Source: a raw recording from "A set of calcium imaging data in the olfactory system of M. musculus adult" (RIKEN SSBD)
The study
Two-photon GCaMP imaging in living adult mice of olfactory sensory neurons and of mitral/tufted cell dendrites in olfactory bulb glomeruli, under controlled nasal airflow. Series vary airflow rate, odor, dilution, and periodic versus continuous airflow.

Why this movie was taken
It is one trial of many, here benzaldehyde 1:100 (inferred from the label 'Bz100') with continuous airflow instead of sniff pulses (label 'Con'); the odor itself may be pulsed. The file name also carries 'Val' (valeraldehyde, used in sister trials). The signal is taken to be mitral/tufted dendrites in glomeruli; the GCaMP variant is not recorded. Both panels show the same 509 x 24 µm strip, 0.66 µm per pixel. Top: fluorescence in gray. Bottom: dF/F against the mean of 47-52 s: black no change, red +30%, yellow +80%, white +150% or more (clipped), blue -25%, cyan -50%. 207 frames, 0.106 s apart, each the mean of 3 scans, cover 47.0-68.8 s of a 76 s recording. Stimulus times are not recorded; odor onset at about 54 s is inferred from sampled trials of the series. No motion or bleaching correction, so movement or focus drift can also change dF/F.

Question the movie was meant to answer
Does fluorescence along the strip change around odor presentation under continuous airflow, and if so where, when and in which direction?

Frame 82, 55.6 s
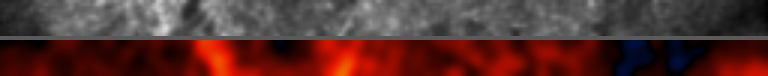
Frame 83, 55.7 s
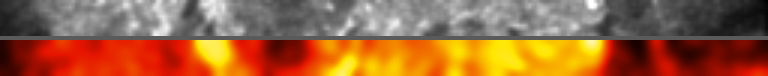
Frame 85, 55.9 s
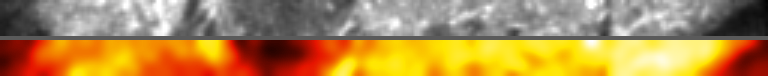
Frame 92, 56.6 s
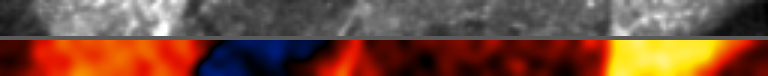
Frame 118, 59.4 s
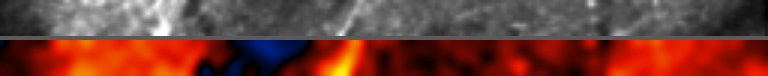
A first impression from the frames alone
Clock-like 1.65 Hz beating in a trial labelled continuous airflow, only during the response. Seen: ten beats about 0.6 s apart with little jitter. No matching rhythm appears at rest, and it stops within about one cycle in all regions. From the notes: sister trials share the period and beat count. Inference: residual breathing should continue outside the odor period but might only become visible when odor is present. Pulsed odor or a misread 'Con' label is the simplest explanation. A circuit rhythm gated by odor is less likely but would be new. The meaning of the whole series depends on which is true.

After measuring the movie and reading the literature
Ten timed beats most likely mark odor pulses
In three of three trials from what looks like the same strip of a mouse's olfactory bulb, three glomerular regions brighten ten times at about 0.6-second steps during the odor response and then stop, which fits a machine delivering odor puffs into steady air better than a brain-made rhythm, although no record of the valve, airflow or breathing was available to test that.

What drives these beats could not be tested: there is no valve, airflow or breathing record, and no blank or periodic-airflow trial. What follows separates what is seen from what is inferred.

Seen: when odor arrives, three glomerular regions of the strip brighten and dim ten times. This holds in nine of nine region-movies: three regions in one benzaldehyde and two valeraldehyde trials. Across all six regions it is 13 of 18; the others give five to nine peaks, where a response is weak or beats fuse. In the middle region the step is 0.601-0.602 s in all three trials. The right-hand region in benzaldehyde differs over ten beats, 0.610 s, but beats two to nine give 0.604 s. The train starts at 55.57, 55.25 or 54.94 s and moves as a block.

At rest I found no rhythm locked to the train. Artificial beats would have been detected at 3-10% of response size on the right and 10-20% in the middle, but only at 20-50% in a weak region. Three of 24 tests nonetheless crossed a 95% threshold, so a faint rhythm remains possible.

Could imaging have made it? Sideways motion at the beat rate is present in all three movies, 0.11-0.25 pixel, above rest; it may itself reflect changing brightness, and focus shifts cannot be measured. It is small beside the 20-190% changes, and the right region lags the middle by about 250 ms in benzaldehyde but leads by 20-40 ms in valeraldehyde, which one shared wobble or flicker would not do. Averaging three scans could fold a 7.8 or 11.1 Hz rhythm into this one at about a fifth of its size; the raw scans are missing, but the swing needed looks too large for this indicator (inference).

Inferred: programmed odor pulses in steady air explain the count, period, block shift and quiet rest, at about 0.85. Airflow pulsed only with odor, or a wrong label, would look the same, at about 0.09. Breathing and an odor-gated circuit rhythm are unlikely but not excluded.

The nearest paper I opened, PMC9145232, already shows mitral/tufted cells following odor pulses at constant airflow. Nothing in kind is new here, only this period, count and readout. The likely source, Iwata and colleagues 2017, could not be read; a summary says odor phase shifts vanish without mechanical stimuli, which calls for such a condition. In these three trials, 'continuous' most likely describes the air, not the odor.

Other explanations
1. Airflow pulsed only with the odor, or a wrong 'Con' label (about 0.09): predicts the same count and period. Against: three trials share the label, and sniff-driven airflow is reported to make mitral/tufted cells oscillate without odor being needed (summary), while no locked resting rhythm was found. Airflow pulses starting with the odor escape that test.
2. Breathing carrying odor (about 0.03): not recorded. It would have to keep E's period within about 1 ms in three trials and give ten beats each time.
3. Circuit rhythm gated by odor (about 0.02): not excluded. Against: same period for two odors and ten-beat stop without ringing in D, E, F.
4. Movement, focus, lamp or aliasing artefact (about 0.01): x-motion at the beat rate is present but small; z-motion and raw scans untested; odor-specific lag argues against one common cause.

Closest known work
Nearest opened: PMC9145232 (passages). Same: mouse mitral/tufted cells couple to odor pulse trains while blank valves hold airflow constant. Different: electrophysiology, natural breathing, 2 and 20 Hz. What is left as new here: nothing in kind; only the 0.6 s period, ten beats and GCaMP readout.
PMC12506969 (passages): cites the likely source on mechanosensory phase coding; own data are airflow discrimination.
PMC6597857 (passages): double tracheotomy, artificial inhalation (150 ms every 4 s), two-photon GCaMP6f. Same: machine-timed nasal drive. Different: airflow is pulsed.
PMC7378796 (passages): GCaMP6f sniff-locking in bulb neurons under natural breathing.
PMC8529024 (passages): moth model; cites Iwata only. PMC10957668 and PMC7485133: opened with search words, no match. PMC8127944, PMC3027679: openings only, not opened.
No open paper found reports an intrinsic odor-gated 1.65 Hz bulb rhythm; searches were limited.

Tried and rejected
- Clock locked to recording start: E train phase modulo 0.6 s is 0.03, 0.37, 0.59 s, so none found.
- Hidden resting rhythm: injected controls; none locked to the train, 3 of 24 over threshold, weak regions inconclusive.
- Earlier manual count dropped two small F detections; replaced by one rule in all 18 region-movies. That rule also finds 3-8 small peaks before and 0-8 after the train per region-movie, so peak counting alone does not show silence at rest; the spectral test is used for that.
- A check 'pre' spectra overlapped the earlier onsets in the other movies; replaced.
- Motion: first method failed in two movies, second worked with a positive control in all three.
- Period equal in every region: narrowed, F in main differs over ten beats.
- My earlier '0.3% agreement' holds for E only.
- Growing lag of F behind E in benzaldehyde: one trial, carried by first and last beats, not pursued.

